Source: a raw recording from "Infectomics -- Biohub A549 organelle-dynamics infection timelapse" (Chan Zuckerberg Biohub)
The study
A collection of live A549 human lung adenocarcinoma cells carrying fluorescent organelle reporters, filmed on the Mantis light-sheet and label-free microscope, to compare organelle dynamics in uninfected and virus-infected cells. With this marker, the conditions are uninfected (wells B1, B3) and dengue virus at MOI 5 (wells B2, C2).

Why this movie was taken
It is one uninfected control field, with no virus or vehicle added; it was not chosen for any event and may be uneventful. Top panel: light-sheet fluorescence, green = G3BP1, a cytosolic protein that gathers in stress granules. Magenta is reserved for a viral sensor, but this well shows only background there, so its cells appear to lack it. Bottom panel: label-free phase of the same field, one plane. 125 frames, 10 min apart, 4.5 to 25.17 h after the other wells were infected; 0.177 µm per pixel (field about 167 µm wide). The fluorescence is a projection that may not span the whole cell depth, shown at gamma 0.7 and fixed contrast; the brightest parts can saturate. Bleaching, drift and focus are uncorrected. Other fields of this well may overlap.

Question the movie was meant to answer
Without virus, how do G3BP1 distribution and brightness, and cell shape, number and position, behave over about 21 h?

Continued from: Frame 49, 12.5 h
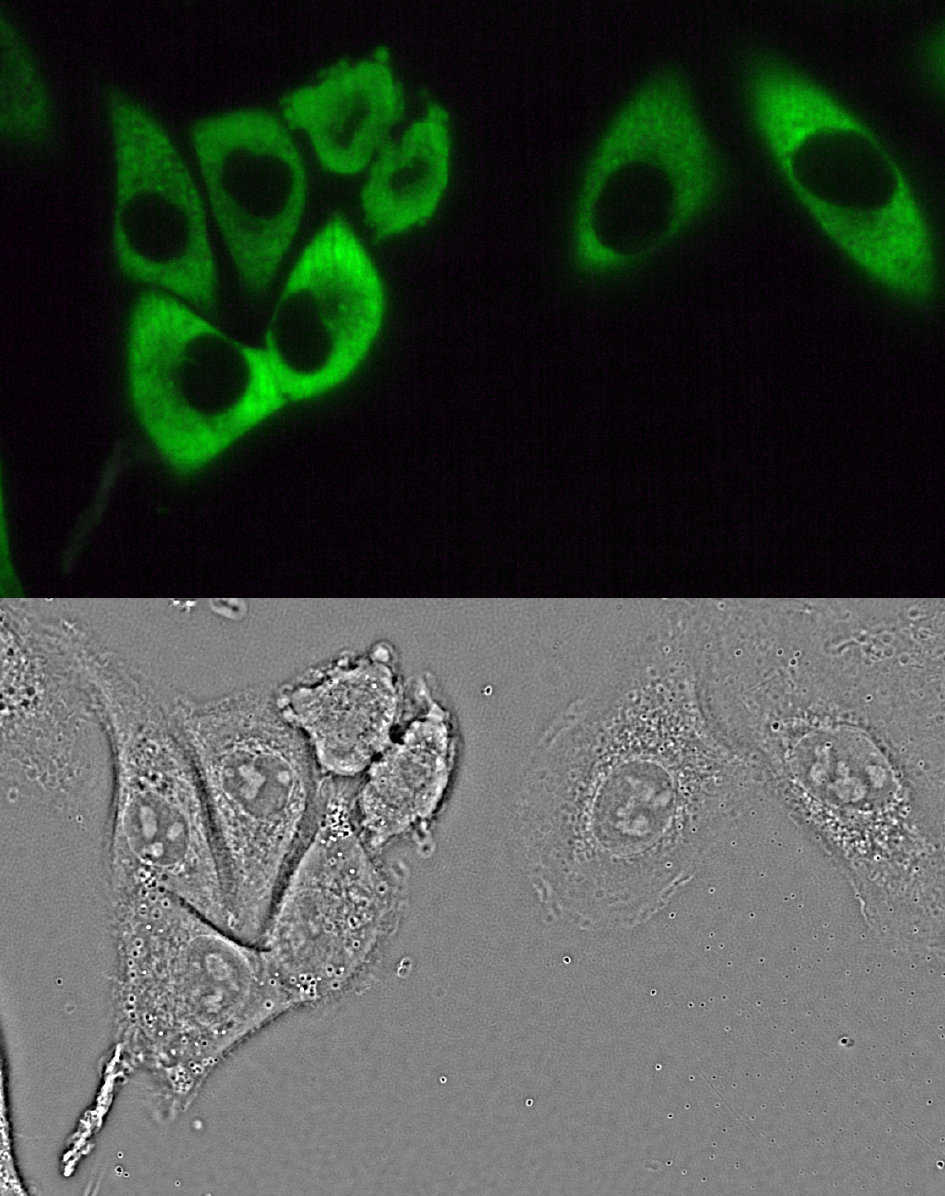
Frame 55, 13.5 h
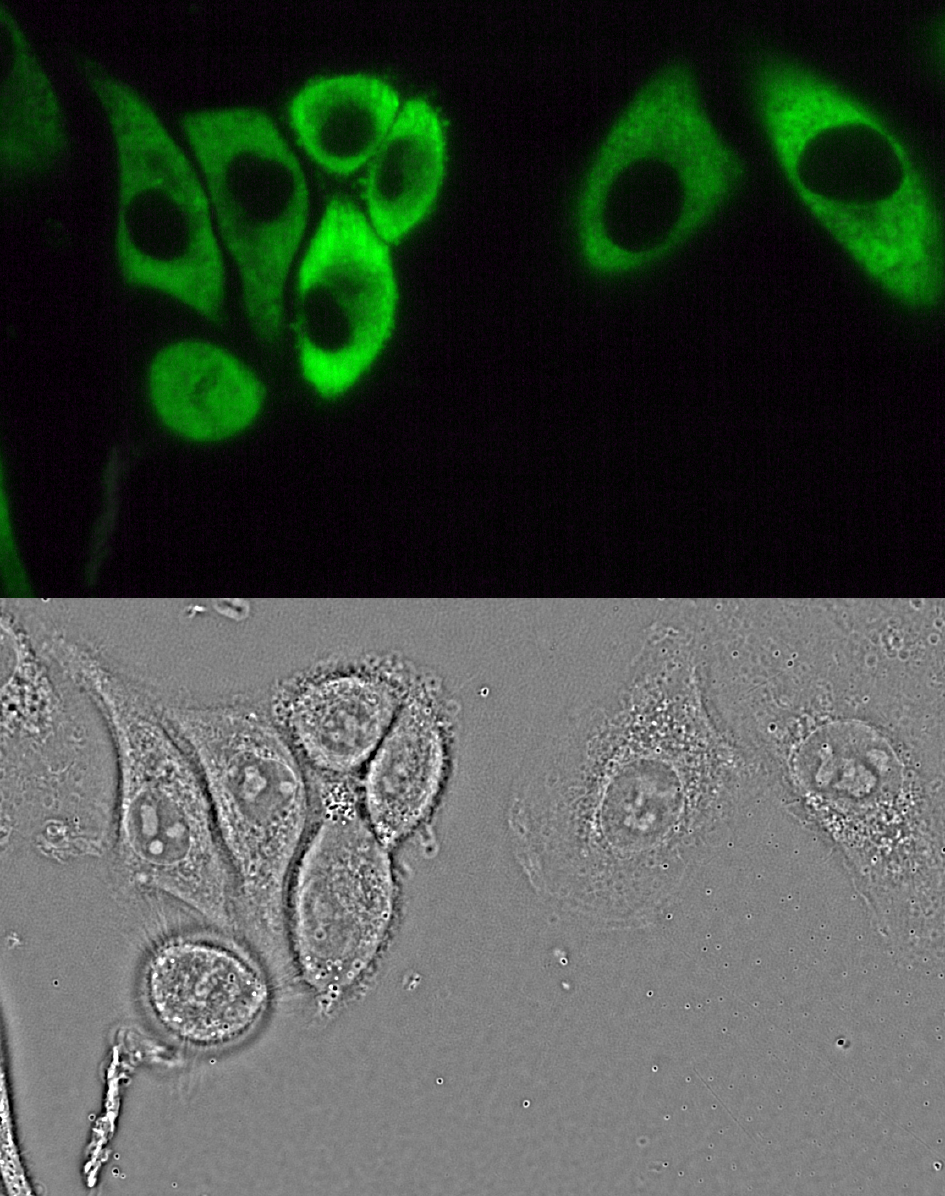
The lower left island cell enters mitosis while the upper right cell's daughters return to interphase organisation. Its nucleus still excludes G3BP1 at 13.2 h, but by 13.3 h G3BP1 has entered, indicating nuclear envelope breakdown while the cell is still angular. Within 10 more minutes it rounds up, probably through cortical actomyosin tension and osmotic swelling, and phase shows fine retraction fibres around it. A faint, irregular G3BP1-poor region inside is probably condensed chromosomes, with no sign yet of separation.

The two daughters calm their blebbing, and their growing G3BP1-free nuclei, with nucleoli visible again by 13.5 h, show that their envelopes have re-formed.

The lower right cell parts from the lower left cell from about 12.8 h, lengthens and presses against a daughter, while the middle cell extends a tail into the gap. This parting, and only one of the two entering mitosis, confirm that the closely apposed lower pair are separate cells. Neither mitotic exit nor entry brings visible stress granules.

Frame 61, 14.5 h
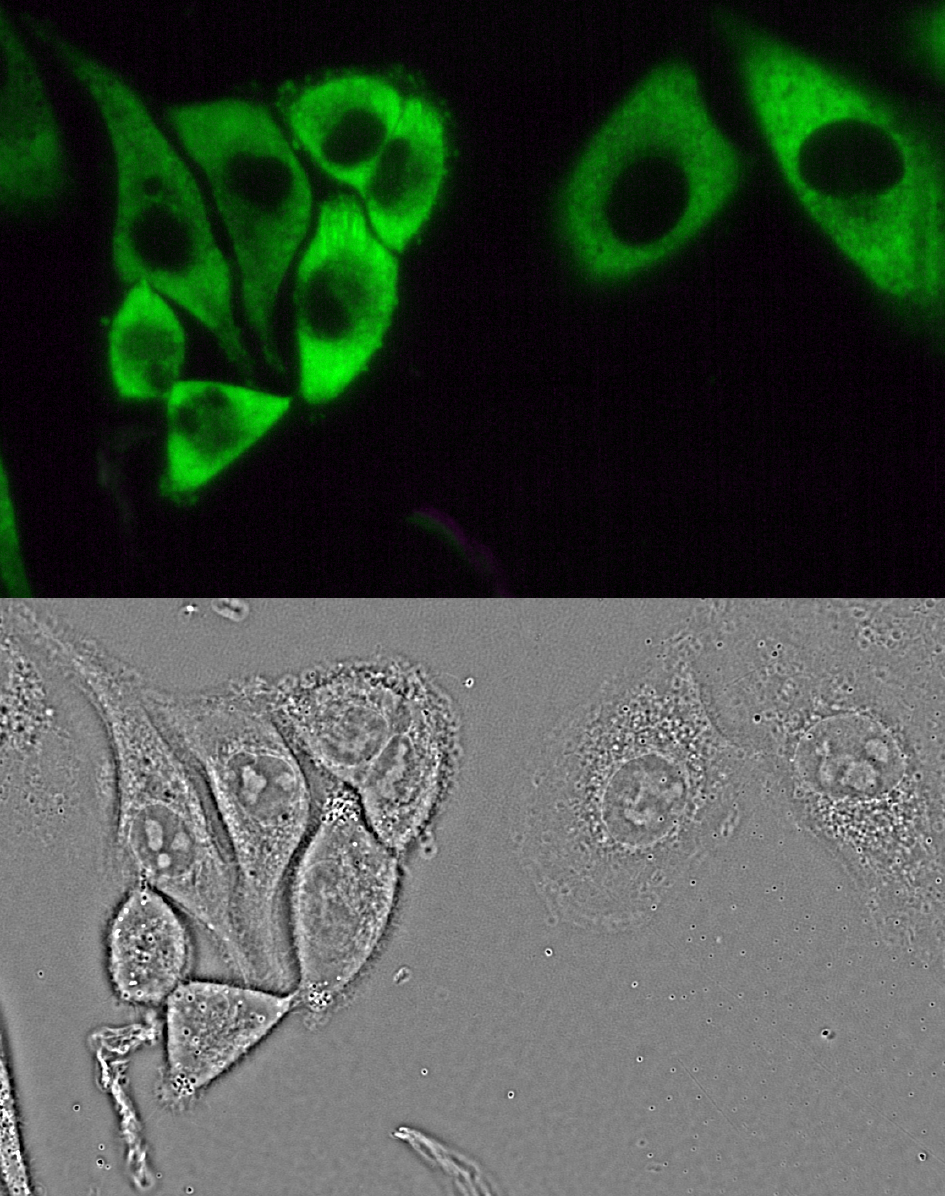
The lower left cell completes mitosis, passing from nuclear envelope breakdown at about 13.3 h to a cleft between two daughters at 13.8 h. Anaphase falls between frames. The left daughter blebs strongly, probably from cortical contractility, then smooths into a sphere by 14.0 h.

The sisters then re-spread at different rates. The right daughter already has G3BP1-poor areas at 14.0 h, probably its re-forming nucleus, and reaches the lower right cell by 14.2 h. A thin G3BP1-containing strand ran between them at 13.8 h, so an attachment kept through mitosis probably guided its return. By 14.5 h its straight edges suggest tension between adhesions. The left daughter stays rounder, its nucleus is fainter, and it draws a point toward the leftmost cell only by 14.5 h. Both brighten, probably as nuclear exclusion and settling concentrate G3BP1 in the imaged depth.

The earlier daughters flatten together, while the leftmost and middle cells extend tails toward the new pair. No stress granules build up.

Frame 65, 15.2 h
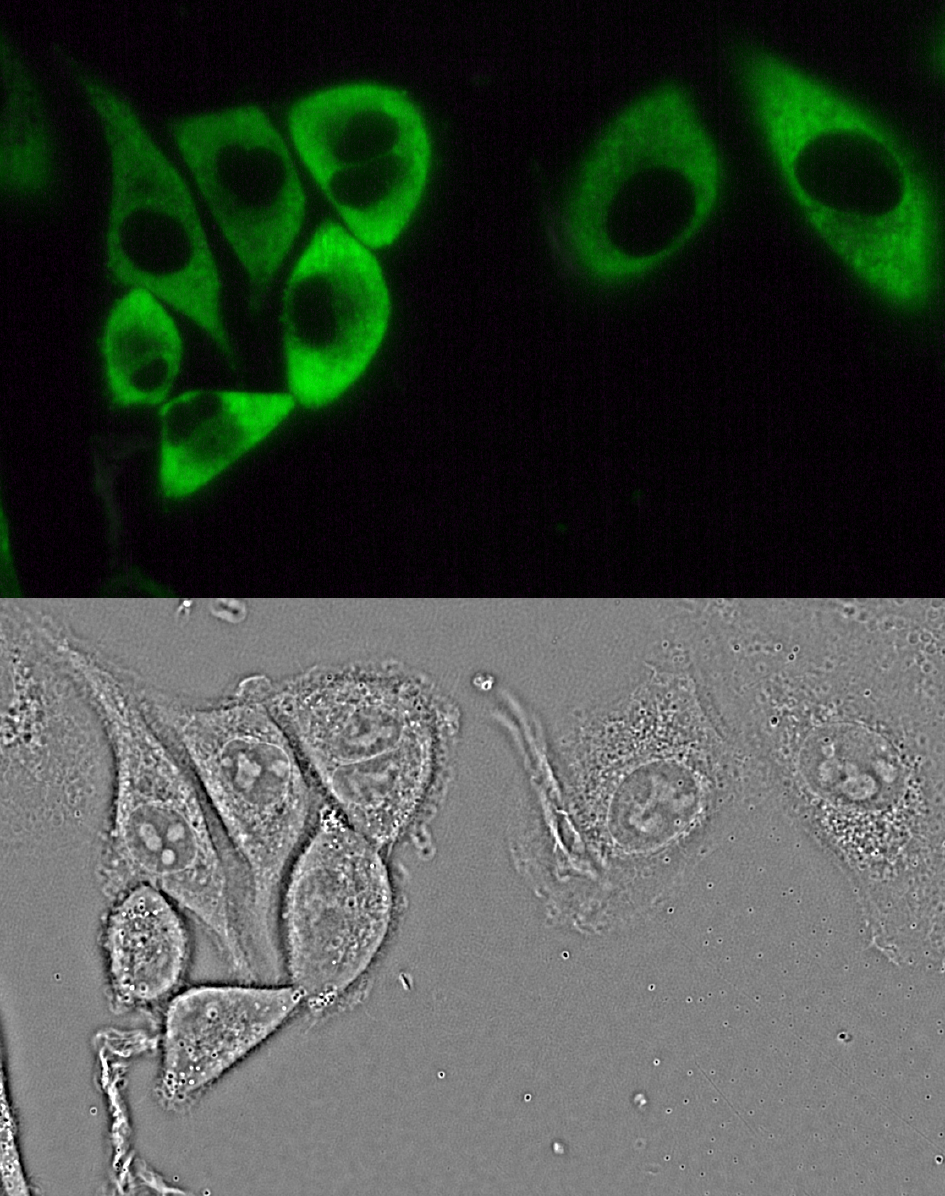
The two earlier daughters at the island's upper right are settling into one smooth-edged unit. Their nuclei swing face to face by 14.8 h and flatten against each other, with only a thin G3BP1-containing strip between them by 15.2 h. The border that still ran between the bodies at 14.5 h is no longer visible in either view, and G3BP1 looks continuous around both ends of that strip, so the cleavage furrow has probably regressed to leave a binucleate cell. Tight apposition or overlap could hide a border, though, as it did in the lower pair.

In the newer sisters, G3BP1-poor compartments sharpen beside larger, dimmer areas. These are probably re-forming nuclei or their lobes, but the cells are too thick for phase to exclude vacuoles.

The lower right cell's blunt upper end narrows to a point as the stripes there fade; these were probably cytoplasm channelled between actin bundles. The middle cell's tail thins in G3BP1 while phase still shows it extended, and the leftmost cell's vacuole fades. No stress granules build up.

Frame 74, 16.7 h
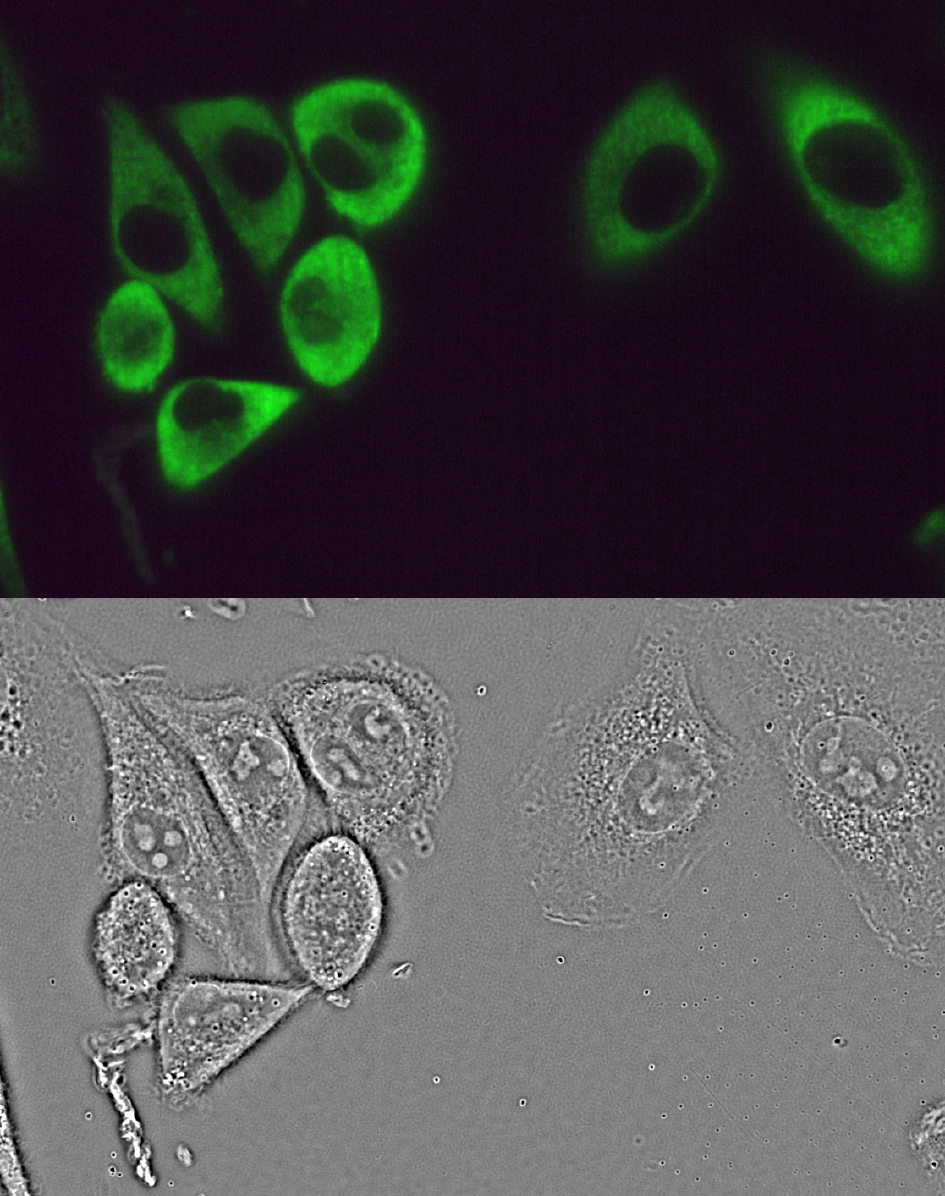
The lower right cell becomes the third island cell seen to enter mitosis. Its nucleus still excludes G3BP1 at 16.5 h; by 16.7 h G3BP1 has entered, marking nuclear envelope breakdown, and the irregular poor region left inside is probably condensed chromosomes. The cell draws in its pointed ends, opening gaps to its neighbours, and becomes a smooth, thick-edged oval, as expected when mitotic cortical tension rises. No chromosome separation is visible yet.

The upper right pair now looks more convincingly like one binucleate cell: its nuclei, each with nucleoli in phase, move apart, and continuous G3BP1-rich cytoplasm fills the space with no border in either view. Cytokinesis probably regressed there.

In the newer right sister, the G3BP1-poor compartment enlarges into a lobed shape, probably its nucleus flattening and expanding as the cell spreads; phase begins to show its outline. The left sister's dark compartment disappears by 15.8 h while its dim centre stays, but in such a thick cell a shift in depth could explain this, so the compartment's identity remains open. Stress granules remain absent.

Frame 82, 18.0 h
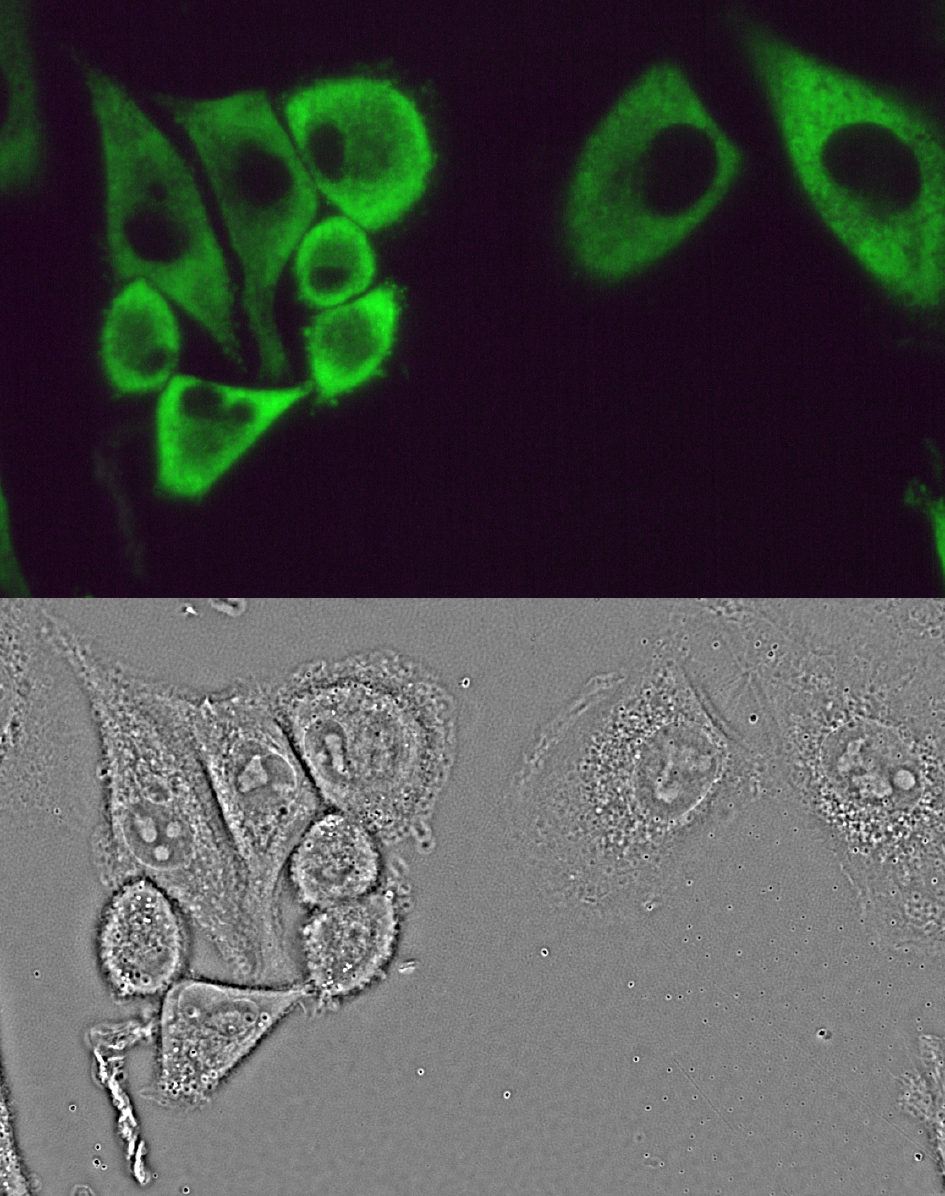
The lower right island cell completes division, moving from a rounded mitotic cell to two daughters within about 40 minutes. At 16.8 h G3BP1 fills a sphere around patchy, unseparated chromosomes; by 17.2 h two G3BP1-poor bars mark anaphase and the furrow has begun to pinch. By 17.3 h two daughters lie apart, the lower one blebbing. From 17.5 h G3BP1-poor, lobed regions in both suggest nuclear envelopes re-forming. By 18.0 h the lower daughter is becoming angular and spiky, reaching the tip of the neighbouring lower right sister, while its twin stays rounder. Abscission cannot be judged.

A brief focus excursion at 16.8 h reveals a large G3BP1-poor centre in the left sister of the previous division, so its nucleus probably sits high in a still-rounded cell. Its smaller, sharper compartment is visible again by 17.5 h, so this comes and goes with the imaged depth and may be a lobe of that nucleus or a vacuole.

One nucleus of the upper right pair fades, probably lifting out of depth, because the other still excludes G3BP1. Stress granules remain absent.

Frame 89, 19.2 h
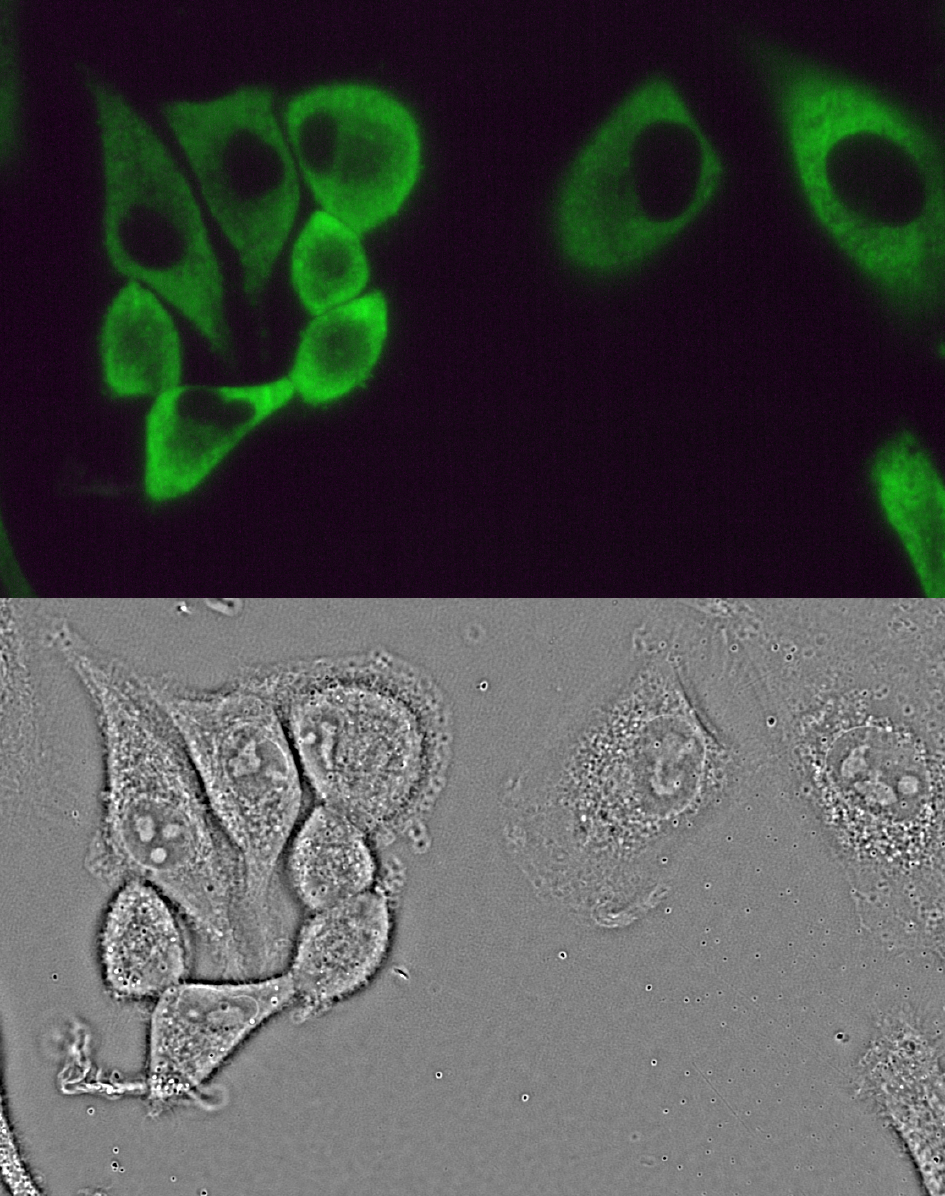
The newest daughters are rebuilding epithelial contacts while they remain thick. Their spikes and blebs diminish as cortical contractility probably relaxes. The upper twin turns from a sphere into a polygon wedged between the upper right pair and its sister. The lower twin's point of contact with the neighbouring lower right sister broadens into a short border by 19.2 h, probably through new adhesion. Both keep dim centres, and the upper twin's sharper G3BP1-poor compartment fades, so their nuclei probably sit partly outside the imaged depth.

The middle cell's tail loses its G3BP1 signal, mostly by 18.7 h, yet phase still shows a thin sheet there, indicating thinning rather than full retraction; a shift in depth may exaggerate the change. The lower right sister's lobed nucleus stays well defined as it spreads.

A new cell arrives below the spread cells: its ruffled front probes at 18.3 h, falls back, then its smooth body moves in by 19.2 h. Slight overall dimming could be bleaching or focus, and no stress granules form.

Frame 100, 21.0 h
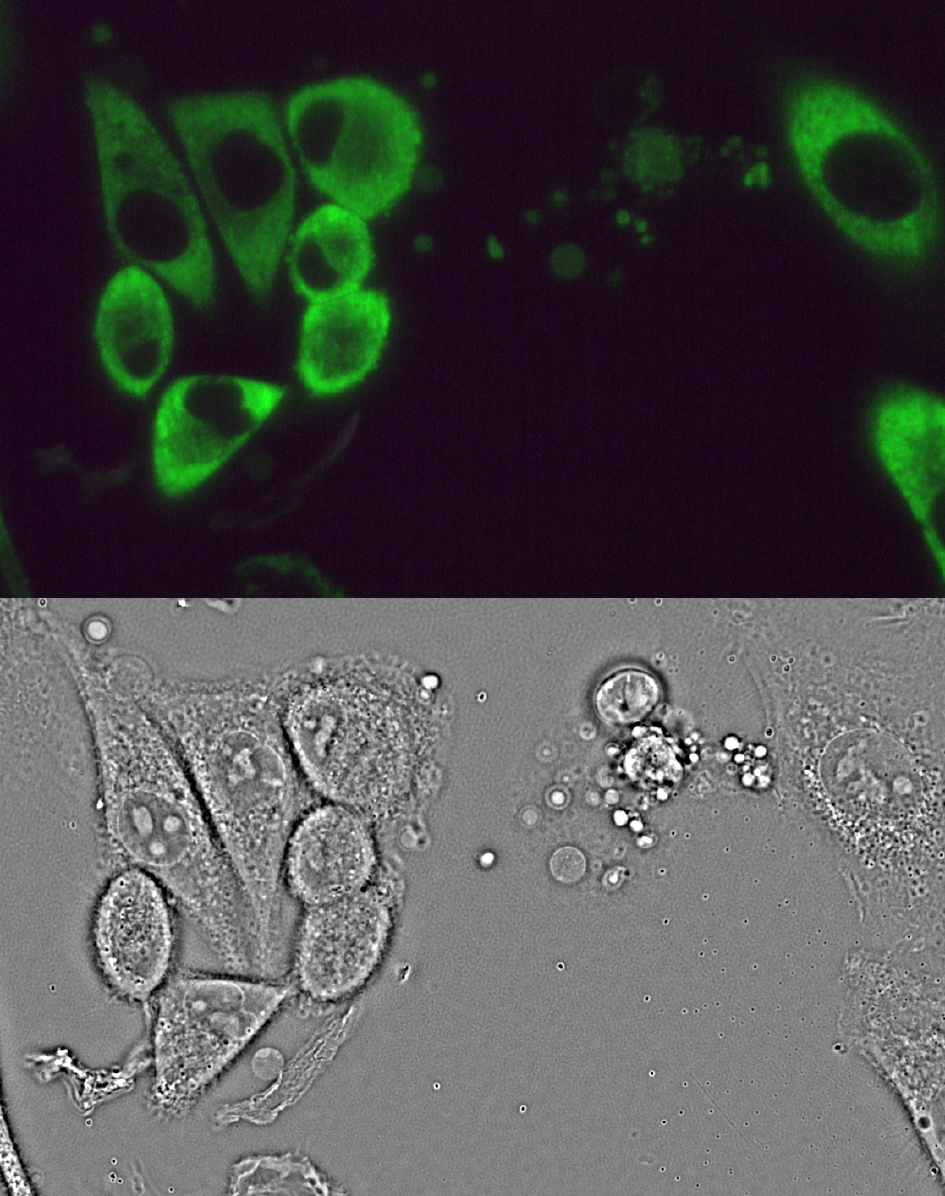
The spread cell nearer the island dies, most likely by apoptosis, although this movie carries no caspase marker. It is still flat with even G3BP1 at 19.5 h; by 19.7 h it has withdrawn its lamella and stands compact among fine fibres, and by 19.8 h it bursts into blebs filled with G3BP1, probably driven by actomyosin contraction. Its nucleus still excludes G3BP1 then. By 20.3 h most G3BP1 sits in separated fragments around a depleted core, and from 20.5 h some fragments become pale, round and dimmer, suggesting swelling and leakage as their membranes fail (secondary necrosis). At 20.7 h the core itself breaks up: a large clear body balloons out beside a granular mass that still holds weak G3BP1. No stress granules preceded the collapse at this sampling; the few specks at 19.8 h came with it. With no virus here, this is baseline death, whether spontaneous or imaging-related.

The neighbours keep dispersed G3BP1. The upper newest twin regains a clear G3BP1-poor compartment from 19.5 h, probably its nucleus settling into the imaged depth. The lower twin and lower right sister lose their contact at 20.8 h, so that new adhesion was not yet stable.

